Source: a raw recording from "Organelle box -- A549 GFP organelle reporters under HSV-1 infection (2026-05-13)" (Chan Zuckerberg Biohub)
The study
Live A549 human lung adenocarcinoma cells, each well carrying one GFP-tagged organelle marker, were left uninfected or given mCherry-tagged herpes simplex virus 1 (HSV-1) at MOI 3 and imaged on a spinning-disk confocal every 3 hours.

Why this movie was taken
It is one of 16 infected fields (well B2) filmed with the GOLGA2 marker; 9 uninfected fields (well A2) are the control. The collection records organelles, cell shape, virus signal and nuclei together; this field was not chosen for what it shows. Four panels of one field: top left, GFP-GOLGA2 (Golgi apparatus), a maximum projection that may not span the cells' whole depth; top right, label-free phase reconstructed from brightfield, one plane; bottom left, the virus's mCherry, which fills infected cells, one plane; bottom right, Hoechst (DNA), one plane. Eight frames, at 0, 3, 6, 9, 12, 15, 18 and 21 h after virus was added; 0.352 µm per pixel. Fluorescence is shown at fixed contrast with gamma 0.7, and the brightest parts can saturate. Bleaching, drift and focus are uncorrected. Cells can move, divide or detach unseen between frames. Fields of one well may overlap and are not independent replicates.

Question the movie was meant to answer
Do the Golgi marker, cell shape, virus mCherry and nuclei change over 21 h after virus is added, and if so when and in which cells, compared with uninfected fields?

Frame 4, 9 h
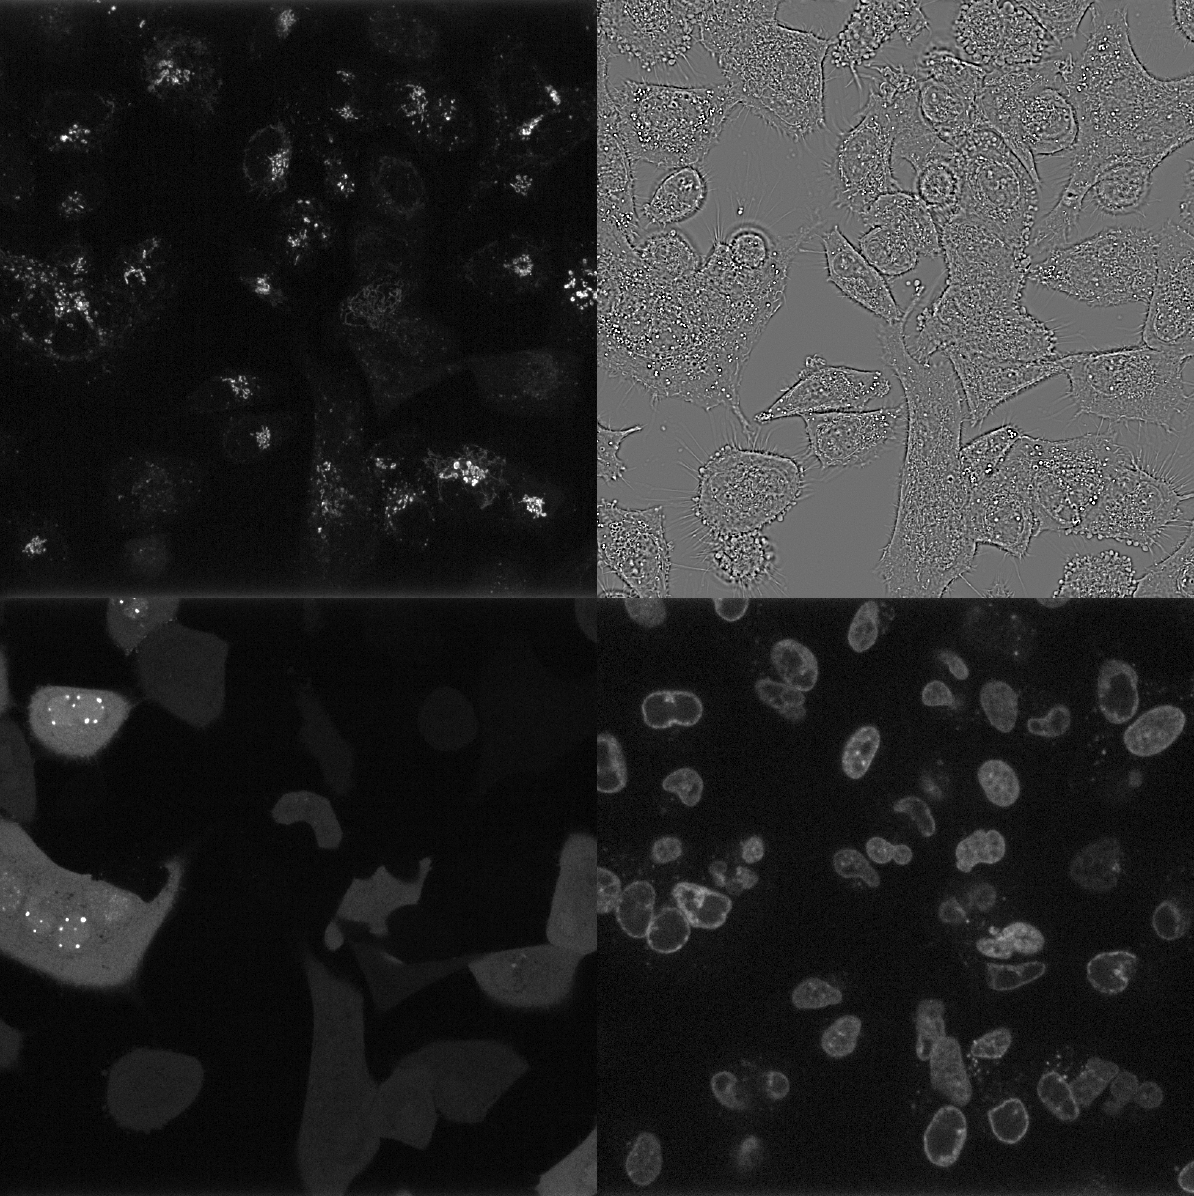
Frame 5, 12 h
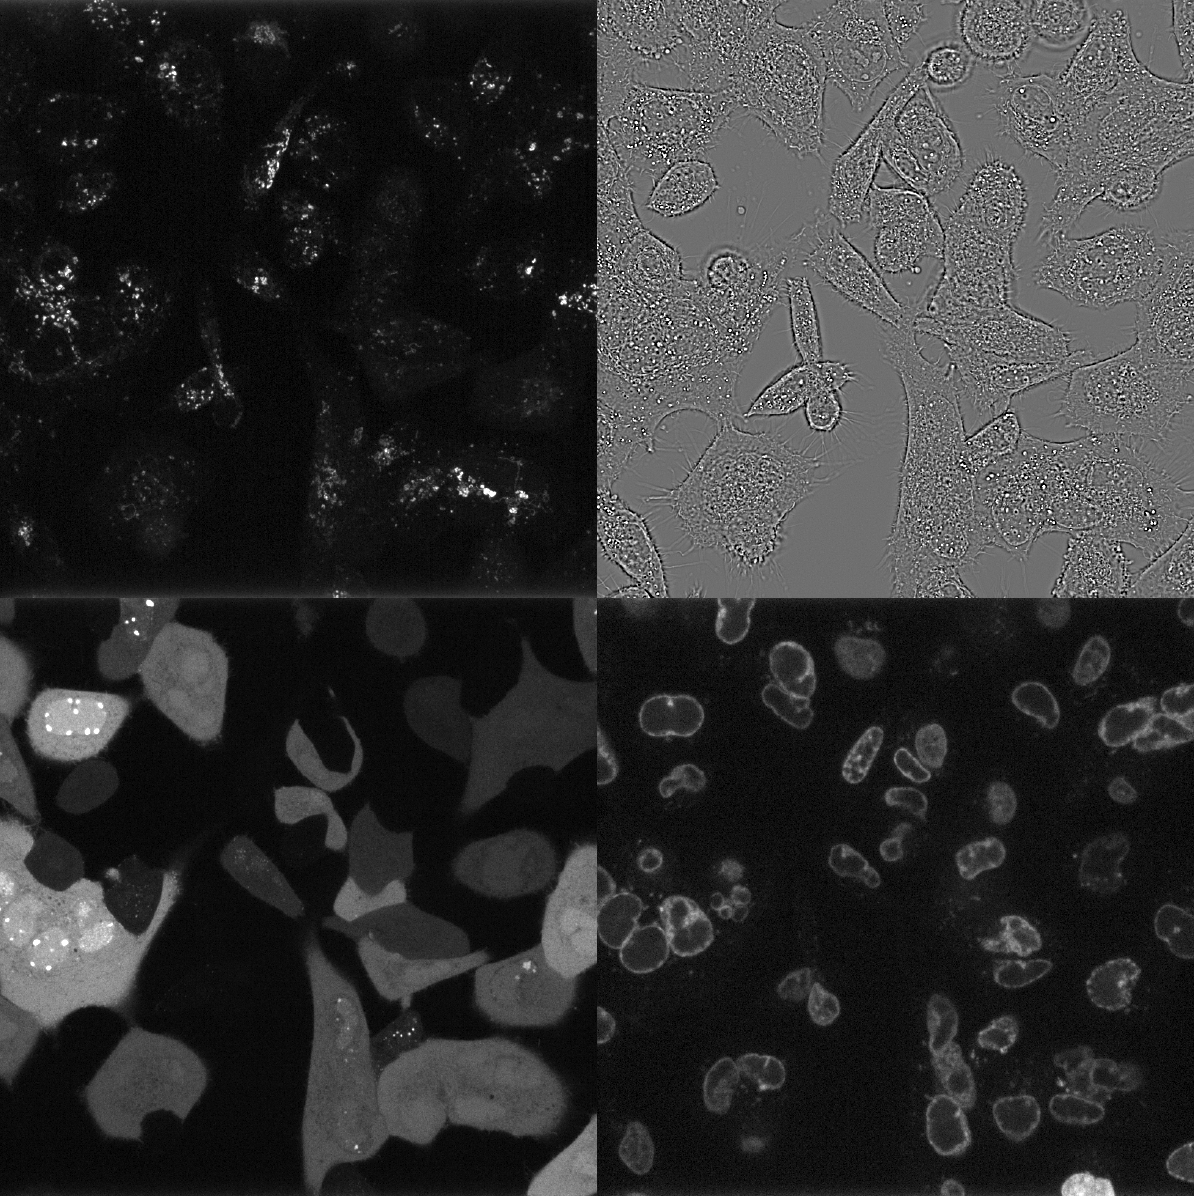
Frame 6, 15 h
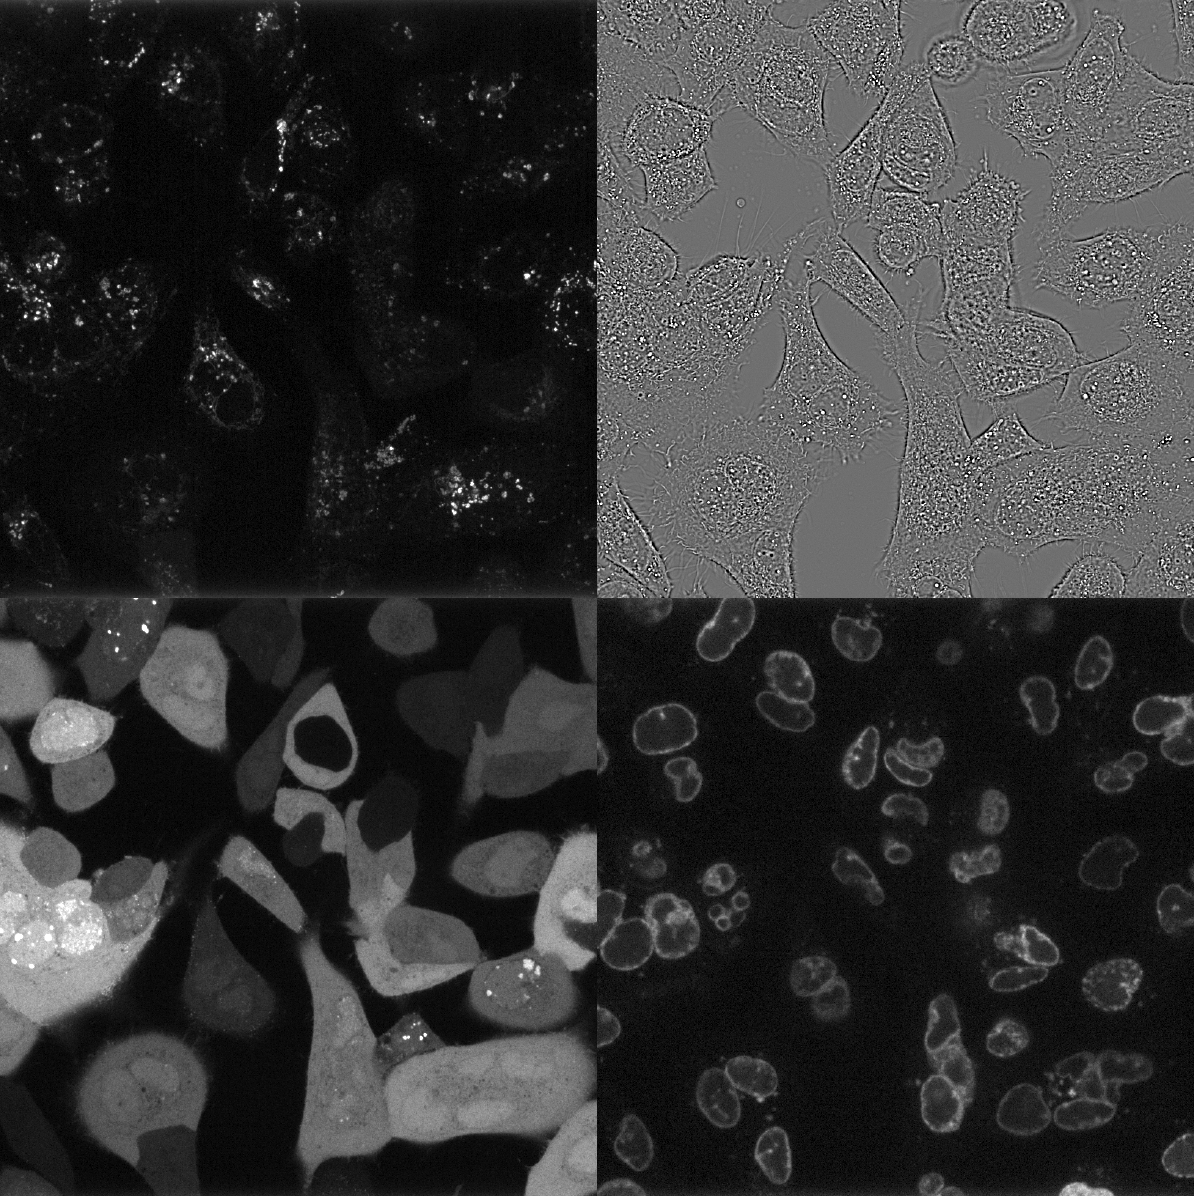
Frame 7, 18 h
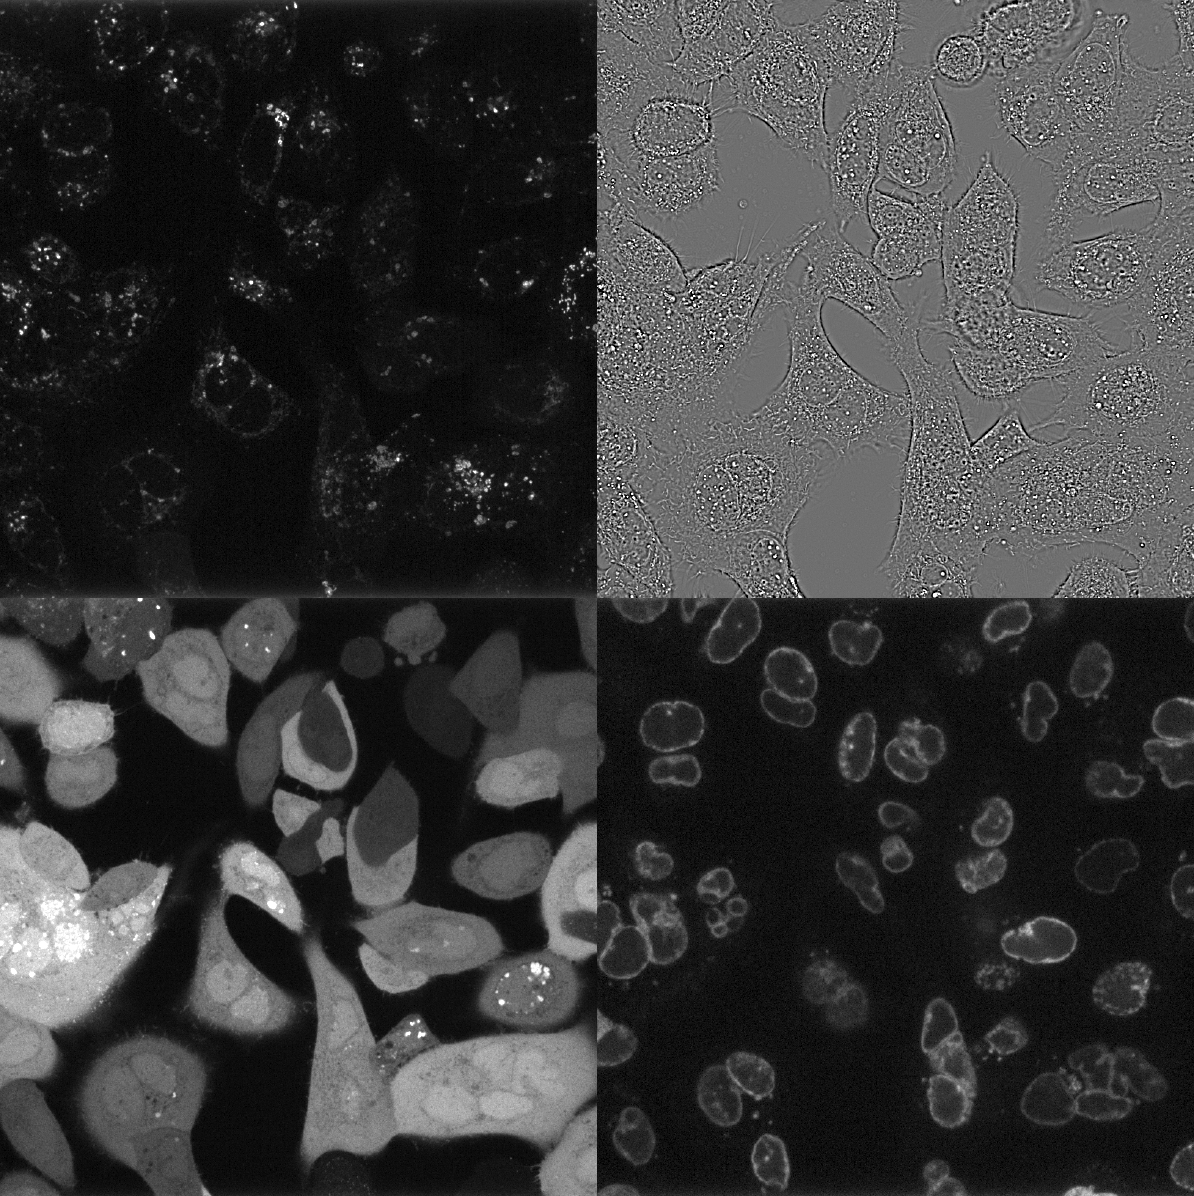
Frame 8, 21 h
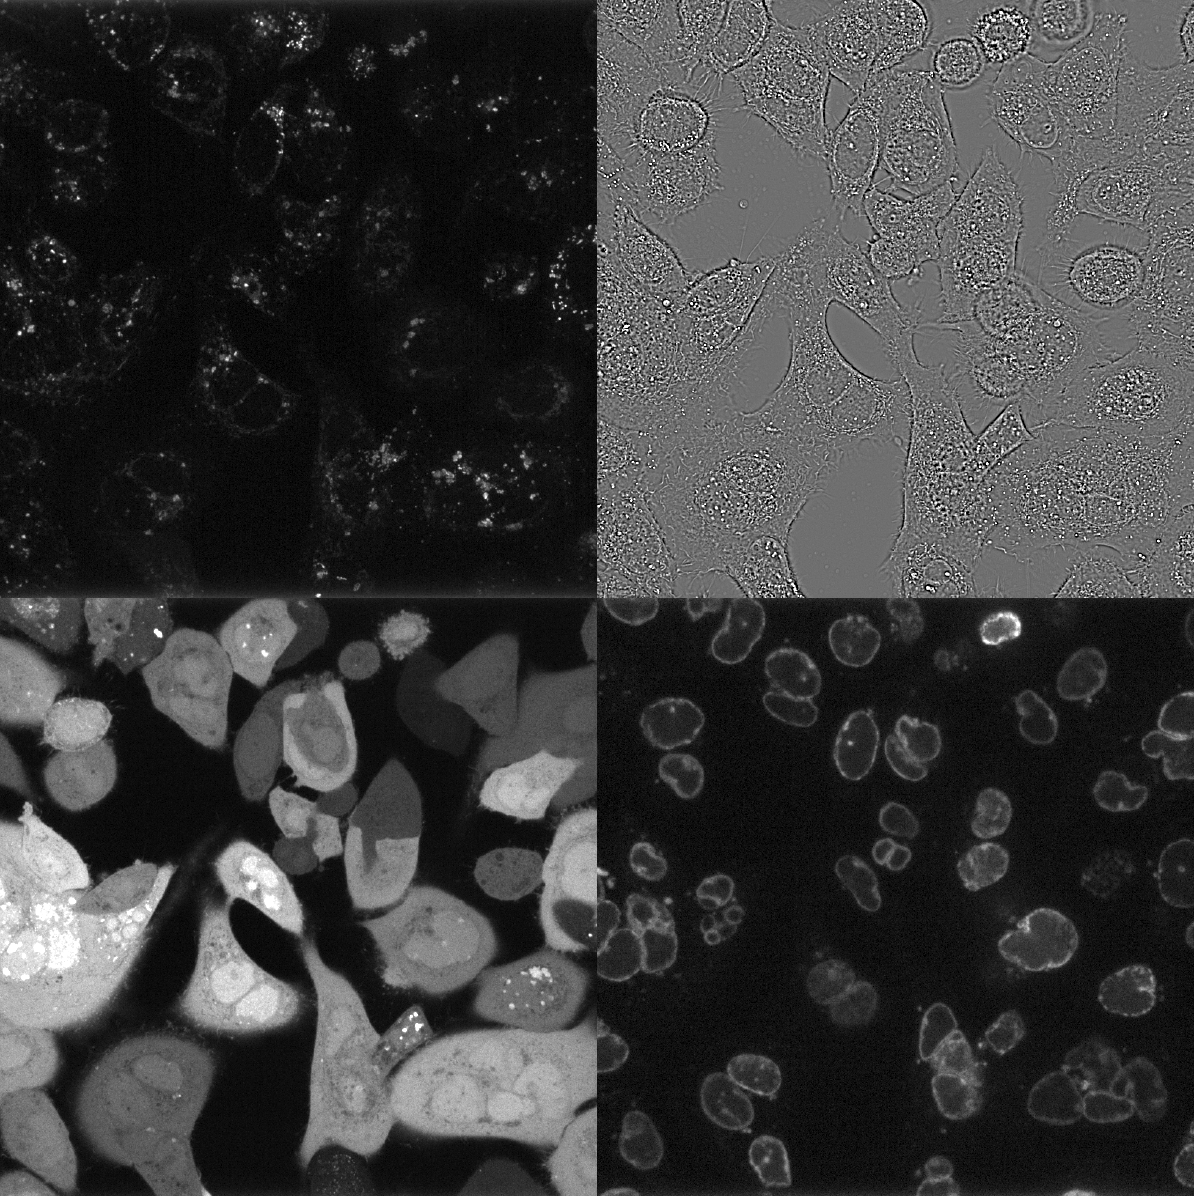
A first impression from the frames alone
Nuclei sharing one infected cytoplasm keep different mCherry patterns for 12 h. Seen: within apparently continuous cytoplasm, two nuclei keep large peripheral foci while neighbours go from granular to densely filled, and the difference persists from 9 to 21 h. Established: HSV-1 replication compartments form from a limited number of genomes per nucleus, and nuclear proteins can be imported from shared cytoplasm. Inference: pattern may be fixed by each nucleus's genome number, entry time or chromatin state, not by the cytoplasmic protein pool. The tag's fusion partner is unknown, so foci could also be reporter aggregates.

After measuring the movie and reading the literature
Nuclei in one fused cell look differently infected
In one fused herpes-infected lung cell, two nuclei from one original cell kept bright viral-reporter spots while a nucleus from a neighbouring cell filled densely instead; of 13 multinucleate cells looked at, only 2 showed such a long-lasting difference, and in 2 others it was gone within three hours.

The tests that would show why nuclei differ (genome counts, membrane label, mCherry z-stacks, identity of the tag) cannot be run on these data. What follows is a pattern in one syncytium, partly repeated.

When infected cells fuse, do their nuclei then look alike? Not always. Here two nuclei (A, B) were a touching pair in one cell from the start, and a third (C, two-lobed, bright with Hoechst) belonged to its neighbour. By 6 h mCherry formed one step-free object across both, so they had probably fused, although an unrelated cell had almost the same brightness (1.77 against 1.8-1.9). A and B already had patchy nuclear signal; C was as smooth as cytoplasm. At 9 h A and B had four and six foci, up to 3.3-3.6 times cytoplasm, and C faint granules. C then filled: its bright fraction rose from 0.12 to 0.61 by 15 h and stayed near 0.6, while B stayed at or below 0.27 and A at or below 0.38. This holds when outlines change by 2-4 pixels and uses a threshold below clipping.

Some measurements go against a strong claim. Spot counts alone do not separate B from C, and their spot peaks are close by 12 h. A approaches C briefly at 15 h. C's rim is a little less sharp, so a single slice could exaggerate the contrast. Clipping hides C's texture late.

Other cells narrow it further. Of 13 multinucleate cells looked at by eye in four fields of one well, 2 show a lasting foci-versus-dense difference, and the second weakens by 18 h. Two others differ at 9 h but both nuclei have foci by 12 h. Of 4 later-lit nuclei followed, 2 turned dense and 2 gained foci. Some fused cells have only dense nuclei. The uninfected field opened has no signal.

The likeliest account, by inference, is that each nucleus brings its own start time, genomes and host state. Reporter onset is known to vary by more than 3 h between cells (PMC5671993), enough for the transient cases. It does not by itself explain why C stayed without large peripheral foci for 12 h. The first reader's genome-number idea remains possible and unmeasured.

The foci may not be replication compartments: tagged capsid protein VP26 makes similar aggregates (PMC3432071), and the tag here is unknown.

The record has no paper. Nearest in print is cell-to-cell asynchrony; what is left as new is the same between nuclei in one cytoplasm, in a few cells. A capsid- or ICP8-tagged virus with labelled genomes, filmed in 3D every 10 minutes through fusion, would test it.

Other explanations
1. Fluorescent-fusion aggregates rather than replication compartments (about 50% for what the large foci are; compatible with the main account). FOR: compact, bright, edge-located, long-lived, not seen to merge into a compartment; tagged VP26 forms nuclear aggregates depending on tag, cell type and stage (PMC3432071). AGAINST: fusion not stated, record says mCherry fills cells; many cells have few or no foci.
2. Different focal depth or overlapping lobes (about 15%). FOR: mCherry and Hoechst are single slices; C's rim is consistently less sharp and C is two-lobed. AGAINST: C still has a clear rim in the slice, and the contrast lasts from 12 to 21 h while the cell moves.
3. Separate cells pressed together (about 10%). FOR: no membrane label; equal brightness at 6 h could be chance, since another cell was at 1.77. AGAINST: one connected step-free cytoplasm around A, B and C from 6 h to 21 h; an unfused neighbour (E) was visibly dimmer.
4. Saturation or gamma (about 5% for the whole effect). It hides C's texture at 18-21 h, but the bright fraction uses a threshold below clipping.
5. Host-nucleus differences (C's Hoechst is about four times brighter at 0-6 h): about 20% as a contributor, not separable from origin cell.

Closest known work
Nearest: PMC5671993 (opened at passages): time-lapse of mCherry HSV-1; onset varies by more than 3 h between cells, and replication-compartment size varies between cells. Same: asynchrony of a red reporter. Differs: Vero cells, NLS-mCherry, and the passages read compare cells, not nuclei in one cytoplasm. Left as new: asynchrony and differing patterns between nuclei sharing cytoplasm, in 2 lasting and 2 transient cases.
PMC5161387 (opened at passages): fewer than 10 genomes initiate per cell; expression follows genome number. Differs: no syncytium comparison in the passages read.
PMC6546242 (opened at passages): review; compartments within one nucleus are heterogeneous and usually single-digit, and proteins may be shared between them. Differs: within one nucleus.
PMC3432071 (opened at passages): fluorescent VP26 makes large nuclear aggregates; capsids reach a neighbour's nucleus. Same: similar bright foci. Differs: not compared within shared cytoplasm; the construct here is unknown.
PMC8537622 (opened at passages): review; HSV syncytia often have no more than 10 nuclei. Differs: no per-nucleus stage in the passages read.
PMC13757682 (opened at passages): review of nuclear remodelling; searched words matched only reference entries.
PMC5019400 (not opened; abstract): two nuclear patterns of viral genomes in mouse neurons.

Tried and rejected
A spot threshold relative to the nuclear median lost visible foci after 12 h; a local-contrast measure relative to cytoplasm replaced it but also fails in bright cells at 18-21 h, so late claims rest on images and the bright-area fraction. By local-contrast spot count alone, B and C both have 6 at 9 and 12 h: the counts do not separate them, the peak at 9 h (3.59 vs 0.48) and bright area do; by 12 h the peaks are also close (1.06 vs 0.95). Cytoplasm patches in B_2_3, and in the B_2_13 lasting pair at several times, were at dim cell edges, so their ratios are not comparable across time. Field-overlap cross-correlation was uninterpretable. Several large 'lit' objects at 6 h lie at the panel's top or bottom edge in all four movies and look like an edge background, so were ignored. Outlines were hand-placed, not blind. 'A fixed pattern for every nucleus' was rejected: two pairs converged. Searches for nuclear autonomy in HSV syncytia found nothing direct, which is weak evidence of absence.

